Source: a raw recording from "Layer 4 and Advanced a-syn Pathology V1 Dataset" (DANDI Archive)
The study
Alpha-synuclein preformed fibrils, which seed Lewy-like aggregates, were injected into mouse primary visual cortex (V1). Neuronal calcium was then imaged in vivo, in layer 4 at 3-6 months after injection and, in a different mouse line, at a later stage of pathology.

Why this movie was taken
It is one of many runs collected to follow V1 activity over months; it was not chosen for what it shows. Live Scnn1a-Cre:GCaMP8s mouse 1273, 5 months after injection; the file does not say whether it received fibrils or was a control. Two-photon imaging of GCaMP8s, mainly in layer 4 excitatory neurons, which brightens when they fire; aggregates are not labelled. Left: fluorescence. Right: dF/F of the same field against each pixel's 30th percentile in the clip, 0% (black) to +104% (white); speckle is noise and embossed edges are tissue motion. The run is labelled DG, read as drifting gratings; stimulus times are not stored. Excerpt of raw frames 731-1330 of 1500, taken at 10 Hz, 4 averaged per frame (0.4 s), so brief events are blurred; clip time 0-59.6 s. Frames rigidly aligned and smoothed; bleaching not corrected. Spatial scale unknown; the picture may be rotated or mirrored.

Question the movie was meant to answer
Which cells, if any, change in fluorescence during the run, when, and are any changes shared between cells?

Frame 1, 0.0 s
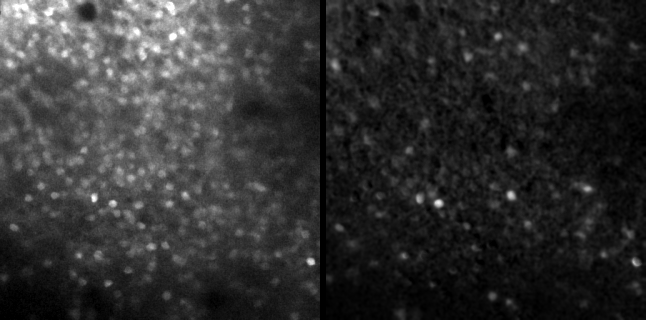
The neurons on view are mainly layer 4 excitatory cells of mouse V1, the main cortical recipients of visual input from the thalamus, which they amplify through local recurrent connections and pass to layer 2/3. When one spikes, calcium enters through voltage-gated channels and binds GCaMP8s. The sensor brightens quickly and dims over a longer time, so a burst should appear as a flash of the cell body lasting a few frames. In other V1 recordings, drifting gratings drive cells selectively for orientation and direction, so each stimulus engages a scattered subset. The run asks who fires, when and whether together; fibril-seeded pathology could alter this, but this animal's treatment is unknown.

At this moment activity is sparse. A few compact somata stand well above their own baselines in dF/F, including a neighbouring pair and a third cell nearby, with weaker ones scattered around, while most labelled neurons stay near baseline. The densely packed, brightest region of raw fluorescence is mostly quiet in dF/F, so its brightness probably reflects expression, depth or optics rather than firing. The round dark gap there is probably a blood vessel. One very bright cell near the field's edge has an embossed rim in dF/F, so part of its apparent change may be tissue motion. A single frame cannot show whether the active cells share a drive.

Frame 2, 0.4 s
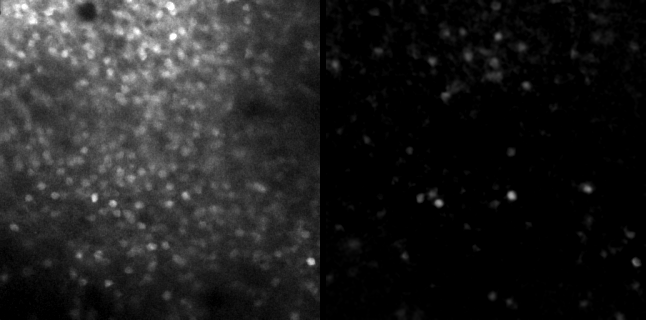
The diffuse signal between the somata falls by about 15% across most of the field within one 0.4 s frame, while the active cells stay lit. That background comes largely from neuropil, the mesh of dendrites and axons that in other V1 recordings is coherent over at least 200 µm and reflects the pooled activity of many neurons (PMC5519560), so shared drive to the population may be ebbing. Resting cells stay just as sharp and lose only about half as much contrast, which argues against a focus change or a simple loss of light, although one step cannot exclude them.

Individual neurons do not follow the drop equally. The third cell loses no more than its surroundings, so it is probably still firing or holding residual calcium, whereas both members of the neighbouring pair dim slightly beyond the background, as if their firing were ending. In the densely labelled region, a few somata and a small diffuse patch stand out more than before. These may be newly firing cells, but a one-frame rise this faint needs confirmation.

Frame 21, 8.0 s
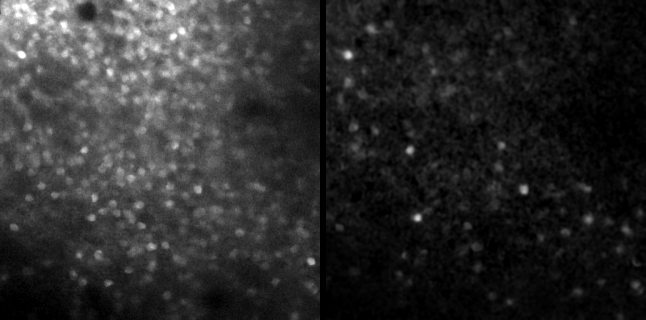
Activity passes from one small set of neurons to another, as expected if the drive to V1 changes every few seconds. The opening pair is near baseline by 2.8 s, while the third cell wanes more slowly, holding about a third of its signal until 3.6 s. Two well-separated somata then flash together, rising at 3.6 s, peaking at 4.0 s and fading in parallel until 8.0 s, which suggests shared tuning or input, though one coincidence is weak evidence. GCaMP8s normally decays within about a second after a brief burst, so these slow fades probably include continued, waning firing.

Another cell fires in two bouts, peaking at 3.2 s and again at 5.2 s with a dip at 4.4 s, then stays raised for several seconds, implying repeated spiking. Others peak late, one at 6.8 s and one newly lit from 7.6 s. The diffuse signal rises by 2.8 s, falls by 5.6 s and returns by 6.8 s, while the brightest somata change on their own schedules, so common dimming cannot explain them. Resting cells stay sharp throughout, so the fluctuation looks more like neuropil activity than axial motion. The faint early somata in the dense region mostly did not persist.

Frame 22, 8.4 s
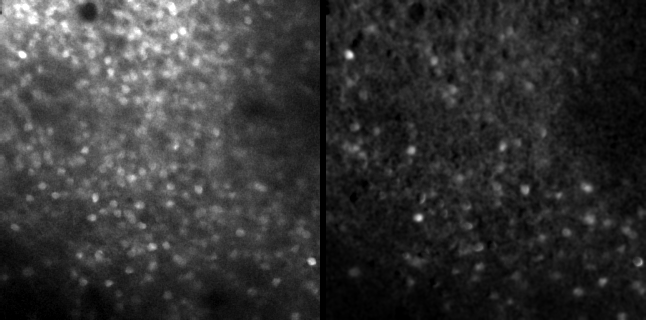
Neuropil signal rises by about 7% across the whole field within 0.4 s, and many scattered somata brighten modestly with it. This could be a brief surge of shared input to V1, since pooled dendritic and axonal activity would lift the background while individual neurons fire.

The tissue also shifts sideways by less than a cell's width in this step. That turns several cells into one-sided crescents in dF/F and leaves dark spots beside others, but a sideways shift cannot brighten the whole field, and the resting cells remain as sharp as before, so a focus change is a poor explanation too. If the animal was awake, movement or arousal could produce both the shift and the surge, but behaviour is not recorded here.

The best candidates for real firing are compact, filled somata, including one in the densely labelled region and one farther out that strengthens from a weak patch. Responses are not uniform: one of the brightest cells at 8.0 s dims while two others stay strong, so the population is not simply brightening together. Later frames must show whether the new signals persist.

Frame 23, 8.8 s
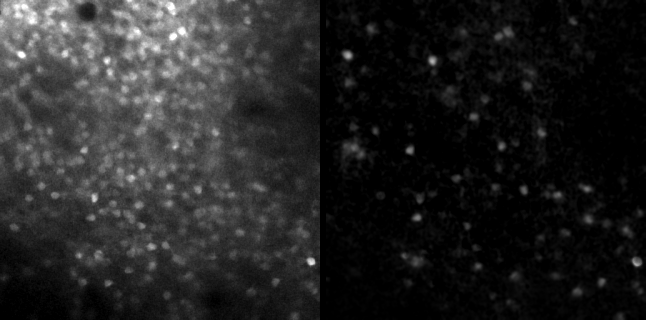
The field-wide surge ends within 0.4 s, leaving a scattered set of neurons above baseline. The diffuse signal falls by about 13% to just above its baseline, and most dark spots and crescents disappear as the tissue returns to its former position. The displacement explains the crescents but not the brightness, and resting cells dim only half as much as the neuropil without losing sharpness, so a short burst of pooled activity is the better reading. GCaMP8s dims quickly enough for that, although a brief change in detected light cannot be excluded.

Individual neurons now diverge from that background. The candidate in the densely labelled region brightens into a compact, filled soma, so it is probably firing. An adjacent pair there and a more isolated cell nearby emerge from faint patches, and one former crescent becomes a filled soma; these may be new responses, but settling tissue could contribute. Several cells that were strong at 8.4 s dim yet stay visible, consistent with waning calcium plus loss of the added background. The overlap could reflect a new stimulus or changing local drive, but without stimulus times neither can be assigned.

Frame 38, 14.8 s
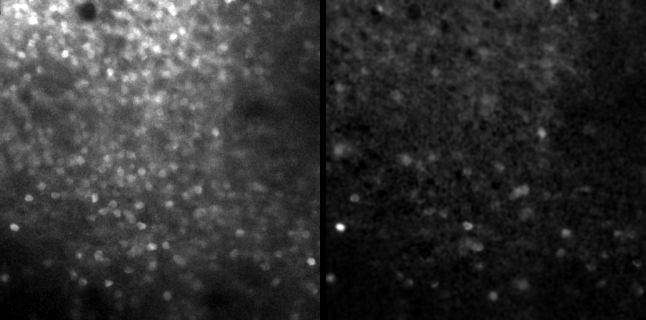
The population falls quiet, surges briefly, and falls quiet again before a few neurons fire strongly. Neuropil signal drops about 10% by 10.0-10.4 s, rebounds across the field to a short peak at 11.2 s, and is low again by 12.0-12.4 s. Most of the scattered set lit at 8.8 s wanes over this time, as expected if that drive ended and calcium cleared. The cell in the densely labelled region fades by 10.0 s and rises only weakly with the rebound, so its burst was short.

At 12.8 s, two neurons near one side of the field brighten sharply together, also in raw fluorescence. Both are strongest near 13.6 s, but by 14.8 s one has fallen by more than half while the other remains bright. They may share input or tuning, yet their firing probably ended at different times. A third, weaker cell stays lit from 12.0 to 14.8 s.

The diffuse signal climbs steadily from 13.2 to 14.8 s while resting cells keep their sharpness, which fits growing pooled activity better than displacement or refocus. One compact soma lights up at 14.4 s and stands out above that background, a likely new response.

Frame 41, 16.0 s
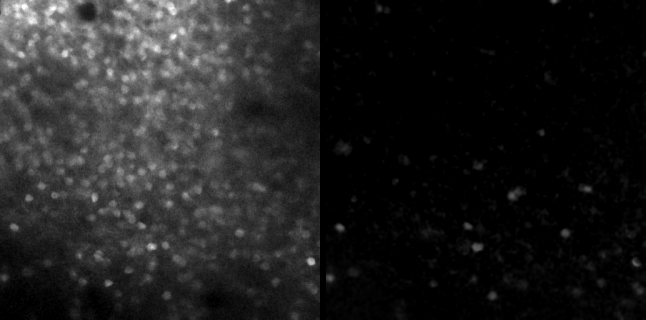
The population loses most of its shared signal over about 0.8 s, and the recent individual responses end with it. Diffuse neuropil signal stays high at 15.2 s, then falls in two steps to at or below baseline by 16.0 s, most completely across the densely labelled region. This graded fall fits waning pooled activity and calcium clearance. The embossed texture at 15.2 s comes from a small sideways shift, and resting cells stay sharp as the signal falls, so refocusing need not be invoked.

The neuron that stayed bright at 14.8 s holds through 15.2 s, then fades to a weak signal. The compact soma proposed as a new response follows a similar course; its persistence supports real firing, and the parallel decline could reflect a shared end of drive.

Other cells resist the drop: one member of an adjacent pair and another soma stand out more clearly at 16.0 s, probably still firing. A further cell emerges at 15.6 s but is already dimming.

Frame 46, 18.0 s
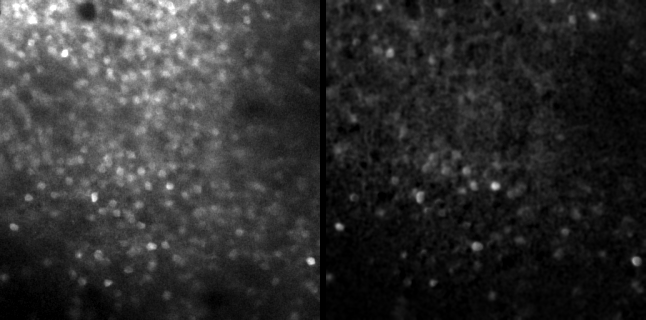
The population passes through a trough as low as the one near 10 s and is then re-engaged, with local recruitment and shared neuropil drive rising together. Through 16.8 s most neurons sit at or below baseline. The paired cell I thought was still firing has faded by 16.4 s, so it was more likely clearing calcium, while the other persistent soma stays lit throughout.

At 17.2 s neuropil signal rises, mainly across the densely and moderately labelled tissue, and climbs to about 24% above the trough by 18.0 s. A neighbouring group of somata appears with it: the brightest peaks at 17.6 s, as does an adjacent cell that then dims, while others emerge later. A soma in the densely labelled region climbs over the same frames and brightens in raw fluorescence. This spread of timings suggests common input, perhaps a new stimulus, filtered by each cell's tuning.

Dark edges at 17.6 s indicate some tissue motion, and one crescent becomes a filled soma only at 18.0 s, but displacement alone explains the sustained, cell-specific rises poorly.

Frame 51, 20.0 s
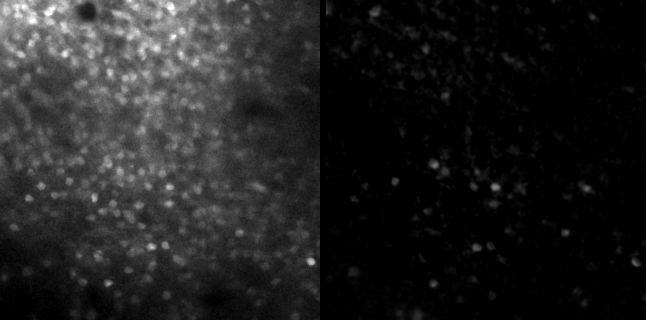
The shared drive that re-engaged the population at 17.2 s ebbs, and the set of active neurons turns over rather than simply switching off. Neuropil signal stays raised at 18.4 s, falls by about 7% at 18.8 s, holds there through 19.2 s, then sinks to baseline or below across most of the field by 20.0 s. The stepwise decline, with resting cells still sharp, fits waning pooled activity; the slanted texture at 18.8 s marks only a small sideways shift.

The soma in the densely labelled region is joined by its neighbour at 18.4 s, and the two fade together by about 19.6 s, consistent with shared input. The former crescent also fades, so its response was short. The brightest cell of the local group outlasts them all and is probably still firing, while its neighbour wanes.

Against the falling background, another soma in that group appears at 19.6 s and stands out more clearly at 20.0 s, a good candidate for new firing. A more distant cell emerges alongside it, but its smeared shape makes motion harder to exclude.

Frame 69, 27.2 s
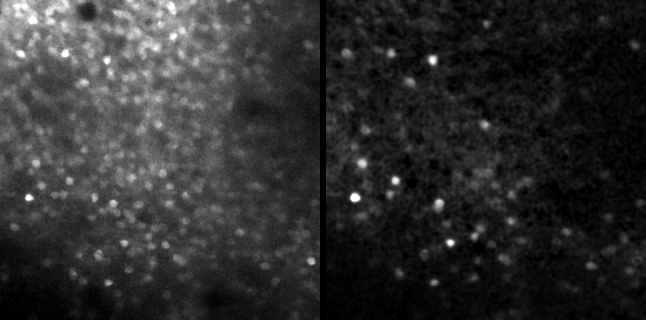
Activity in V1 passes between individual neurons, falls to a low, and then recruits a broader set, with some cells taking part twice. A soma in the densely labelled region flashes at 20.4-20.8 s and wanes over the next seconds, so that region is not silent. The local group lit at 20.0 s fades gradually by 23.6 s. One soma outside it climbs from 20.4 s and is strongest at 21.6-22.4 s. A nearby neuron, weak until then, fires abruptly at 22.8 s and is the brightest through 23.6 s.

At 24.4 s diffuse signal drops by about 10% and stays low to 25.2 s while both cells dim, yet a few others hold or brighten. Resting cells remain nearly as sharp, so this mix fits a turnover of drive better than an axial shift.

Neuropil signal returns at 25.6 s and is highest at 27.2 s. The brightest neuron and its neighbour both relight at 25.6 s, the neighbour peaking at 26.4 s, while new compact somata light up by 26.4-27.2 s, including one at the edge of the densely labelled region that also brightens in raw fluorescence. Their joint return suggests shared input, perhaps a new grating or a local network event. The repeated, unequal responses favour real firing over motion alone, but stimulus times are needed to test tuning.

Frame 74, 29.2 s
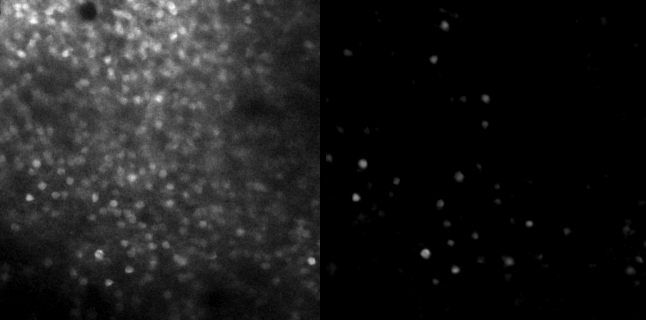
The active set hands over from the 27.2 s neurons to later-responding ones, so the drive seems to recruit cells in sequence rather than as one volley. The brightest neuron stays strong through 28.4 s, then wanes, while its neighbour and the cell at the edge of the densely labelled region have been fading from 27.6 s. Meanwhile another soma climbs at 27.6 s, peaks at 28.0 s and also brightens in raw fluorescence; a nearby cell peaks at 28.4 s, and two more emerge by 28.8 s. One earlier responder dims until 28.4 s, then recovers at 28.8 s, probably by firing again. This staggering fits differences in tuning or local recurrent input, though stimulus timing is unknown.

Neuropil signal ebbs gradually, but at 29.2 s it drops by about 15% in one frame across the whole field, even its sparsely labelled parts, while most active somata dim but remain compact. Resting cells lose only about 10% and stay equally sharp, so a focus change is unlikely. A sudden end of shared drive would fit, because neuropil activity is coherent over long distances in other V1 recordings (PMC5519560), but reduced detected light cannot be excluded. The somata that stand out may still be firing or clearing calcium.

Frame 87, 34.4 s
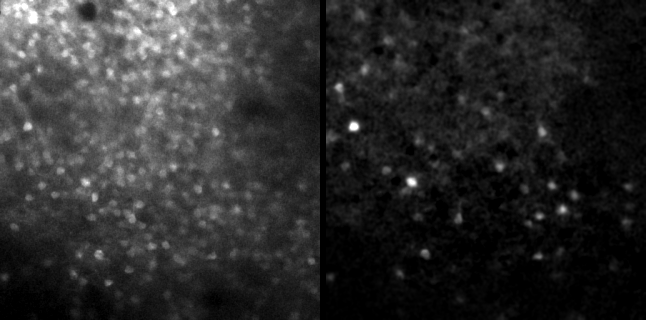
V1's previous ensemble switches off, and a new one builds slowly through the deepest lull of the clip so far until neuropil and somata rise together. Neuropil signal bottoms at 30.0 s, about 19% below its typical level, and stays low until 33.2 s apart from brief partial recoveries, such as one at 30.8 s. The neurons lit at 29.2 s nearly vanish by 30.0 s and mostly do not return with that recovery, so their calcium was probably clearing. Resting cells stay in register and sharp, so refocusing is an unlikely cause of the lull. One soma persists from 29.2 s, remains clear through 34.0 s and is dimmer by 34.4 s.

From 30.8 s a local cluster emerges. Its brightest cell wanes after 32.0 s, while a neighbour persists and is strongest at 34.4 s, so nearby cells do not fire in lockstep. Two separated neurons also climb, one from 30.8 s and another clearly from 32.8 s. Both are strongest by 34.4 s and brighten in raw fluorescence, suggesting sustained firing with converging input.

Neuropil rises in the densely labelled region by 33.6 s, then widely. This graded spread fits growing pooled activity.

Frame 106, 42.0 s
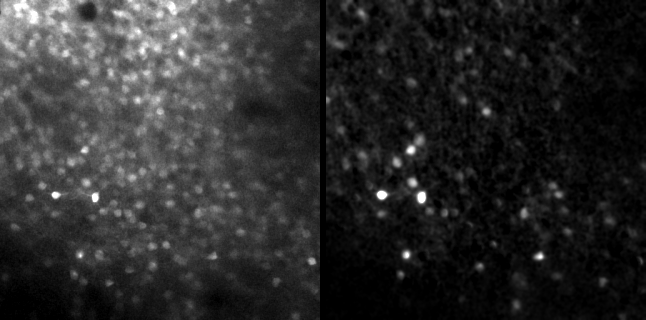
V1's active ensemble turns over again, and firing becomes concentrated in a small local group. The edge-side neuron that was strong at 34.4 s stays near its peak to 36.0 s, falls by about half by 36.8 s, and then wanes slowly to about 40 s. At 36.4 s the neuropil signal drops by about 15% in one frame and begins to recover at 36.8 s. Resting cells lose only about 9% and stay sharp, so a focus change is unlikely. Two adjacent somata brighten at 36.8 s, still below the earlier background level, so they are probably firing.

As neuropil returns at 38.4 s, another neighbouring pair and a separate cell are strong. That cell wanes after 39.6 s, while the pair fades unequally. Two other neurons climb at different rates, one strong by 39.2 s and its partner by 40.0 s. Both remain at or near maximum at 42.0 s, also in raw fluorescence, implying sustained bursts. Thin processes extend from each cell toward the other, probably calcium-filled neurites, which do not prove a connection. The second bright cell of 34.4 s lies nearby; it dims, flares again at 40.8 s and wanes.

Neuropil stays raised from 38.4 to 41.6 s except for a dip at 40.4 s, but these cells rise far more than it does, so shared background cannot explain them; common tuning or local recurrent input could.

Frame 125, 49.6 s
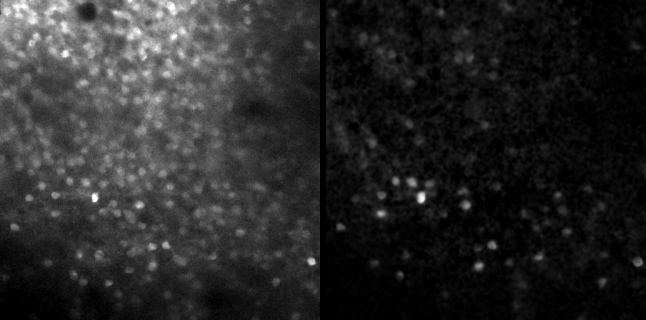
V1's local group breaks up, because its two strongest neurons stop firing at different times, and a partly new set is recruited beside the survivor. The pair stays bright through 43.6 s. One partner declines from 44.0 s, lingers at about half strength to 46.8 s and is weak by 47.2 s, while the other is strong through 47.2 s. Their overlap therefore reflected at most temporary shared drive. The accompanying cells mostly fade too, though one soma next to the survivor remains lit throughout. Two somata farther toward the densely labelled region respond on separate schedules, one flaring around 43 s and again near 47 s, the other at 46 s.

Diffuse signal ebbs across the whole field twice, to lows at 44.8 s and 48.4 s, falling over two to four frames and recovering each time. Such graded swings with sharp resting cells fit waxing and waning pooled activity better than refocusing, though detected light cannot be excluded. The survivor's dip at 48.0-48.4 s and return by 49.6 s probably mark a pause followed by renewed firing. As the second ebb proceeds, two neurons flanking the persistent soma and another nearby brighten, peaking at 48.0 s, the latter also in raw fluorescence. Their signals outlast the low, though one is faint by 49.6 s, so new firing is likely.

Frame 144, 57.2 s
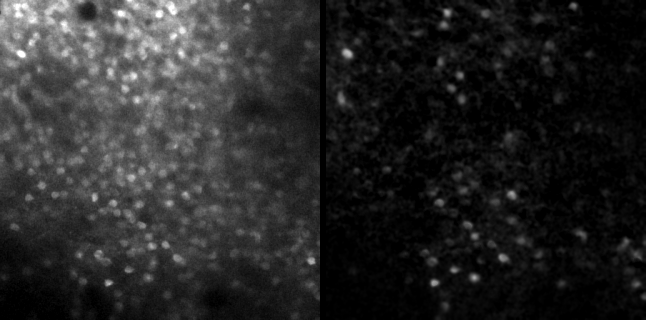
V1's long-lasting local burst ends and activity shifts to new ensembles, eventually including the densely labelled region. The survivor stays strong through 50.8 s but falls by more than half by 52.0 s, also in raw fluorescence. At 50.8 s a loose row of somata flashes in the moderately labelled tissue as neuropil rises, and both ebb by 52.0 s, consistent with brief shared input. Two separate neurons are then strong, one igniting at 51.2 s and the other peaking at 52.0 s, and wane unequally. A third, toward the sparsely labelled edge, flares three times, at 52.4, 54.0 and 56.0 s, with dips between, and is dimmer by 57.2 s, a clear sign of repeated bouts of spiking.

In the densely labelled region, one soma climbs from 53.6 s and remains bright throughout. A chain of four neurons there is clearest at 56.0 s, then dims unequally. Slanted texture around 54.8 s shows motion, but these compact signals outlast it, so firing is likelier. This region is therefore responsive, probably to a different stimulus or local drive.

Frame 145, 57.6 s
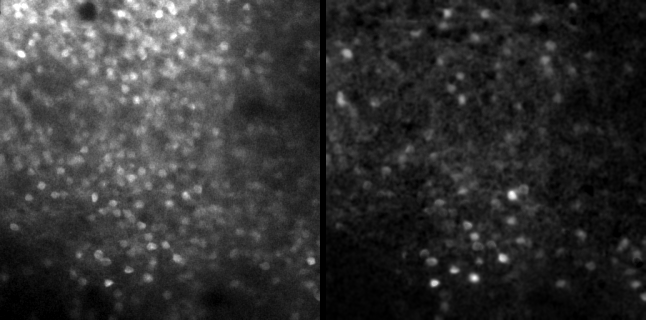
V1 receives a renewed wave of diffuse signal while one neuron fires much harder, so shared drive may be rising with a strong cell-specific response on top. Neuropil brightens by about a tenth within 0.4 s in every part of the field, including the dark, sparsely labelled margin, where dF/F is damped and shows little of it. Such a uniform rise fits pooled dendritic and axonal activity, which is coherent over long distances in other V1 recordings (PMC5519560), but uniformity alone cannot exclude a change in detected light. Small dark spots beside several somata show slight displacement, which would not brighten the whole field.

A compact soma already lit at 57.2 s in the moderately labelled tissue nearly doubles its signal and becomes the brightest there, far exceeding the background rise, so it has probably fired a new burst. Its immediate neighbour appears as a faint ring, also in raw fluorescence, as expected where GCaMP8s is excluded from the nucleus, and probably shares some of that input.

Other neurons diverge: in the chain of four, the last cell climbs clearly while the upper three rise no more than their surroundings. The drive is therefore not recruiting all cells equally.

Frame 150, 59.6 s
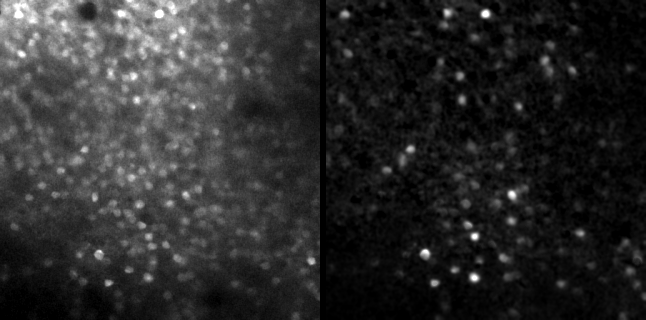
V1's diffuse wave crests and ebbs, while individual neurons join at different times and outlast it. Neuropil is strongest at 58.0 s, declines slowly through 59.2 s, and by 59.6 s has lost more than half of its rise but is still somewhat above baseline. This gradual course fits pooled activity better than a one-frame displacement or refocusing.

One separate soma in the moderately labelled tissue, barely lit at 57.2 s, is strong from 58.0 s and holds that level to 59.2 s, so it keeps firing rather than flashing once. By 58.4 s, a cell in the densely labelled region and another toward the sparse margin brighten strongly, and both remain bright as the background falls, so they are probably firing. Near that margin, a further neuron brightens abruptly into a ring in raw fluorescence at 59.6 s, late enough to suggest different tuning or local recruitment.

The burst neuron of 57.6 s stays strong, dimming only slightly at the end, while its ring-shaped neighbour fades more. The wave thus accompanied staggered, cell-specific firing, not synchronous activation; whether a grating drove it remains unknown.

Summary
Layer 4 excitatory neurons of V1 receive thalamic input and amplify it through recurrent connections. Spiking raises calcium, which GCaMP8s reports. Over this minute, small scattered sets of neurons took turns being active while most labelled cells stayed near baseline. A neighbouring pair and a third cell led at 0.0 s, a scattered set followed at 8.8 s, and two neurons lit up together at 12.8 s. After a quiet phase near 16 s, neuropil and a local group rose at 17.2-18.0 s. A broader set built up by 27.2 s and handed over to later responders by 28-29 s. The deepest lull ran from 29.2 to about 33 s, and another set converged at 34.4 s. The strongest activity was a local burst: two neurons were near maximum by 40-42 s, one fell to half by about 45 s and the other lasted to 50.8 s. Single cells in the densely labelled region had fired earlier, and from 53.6 s it joined in more fully; a neuropil wave at 57.6-59.2 s accompanied staggered firing. This turnover fits changing drive filtered by each cell's tuning, but stimulus times are missing.

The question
The movie answers this partly. It shows clearly that dozens of neurons change: compact somata brighten in dF/F, and the strongest also in raw fluorescence, at 12.8, 34.4, 42.0 and 57.6-59.6 s. Some changes are shared, as in the pairs at 4.0, 12.8 and 42.0 s and the row of somata at 50.8 s, but partners often fade separately, so sharing is brief and incomplete. The whole field's background also rises and falls by 10-20%, even in sparsely labelled tissue. Resting cells stay sharp and in register during these swings and change somewhat less than the neuropil, so motion and refocusing explain them poorly; pooled neuropil activity fits best, but a change in detected light cannot be excluded. The movie cannot show whether gratings drove any response, or whether fibrils altered it.

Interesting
1. Neurons rejoin the active set with different partners. One member of the 0.0 s pair is one of the two brightest at 42.0 s, with a new partner, and the opening third cell is the burst neuron of 57.6-59.6 s. This could mean overlapping tuning or flexible local ensembles. I am fairly confident of the cells' identity, but not of the cause. Repeated, timed gratings would separate tuning from spontaneous recurrence.

2. The local burst lasted about 12 s in one neuron, well beyond expected GCaMP8s decay, with thin processes reaching from each cell toward the other at 42.0 s. It could be strong tuning, recurrent excitation or hyperexcitability. Sustained firing is likely; a connection is a guess. Blank-screen runs, paired recordings and comparison with known controls would test this.

3. The background peaks tend to recur about every 4 s (for example 11.2, 15.2, 27.2, 35.2, 39.2, 46.8, 50.4, 54.4 and 58.0 s), a modest rhythm here. In runs with the same label from two other mice, somatic onsets cluster strongly on a 4 s cycle, and in one the neuropil does too; the somatic onsets in this clip do not. A regular grating schedule reaching neuropil more reliably than single cells could explain it, and neuropil was the more reliable responder to gratings in other V1 work (PMC5519560). Confidence is moderate for the rhythm and low for the cause. Stimulus timestamps would settle it.

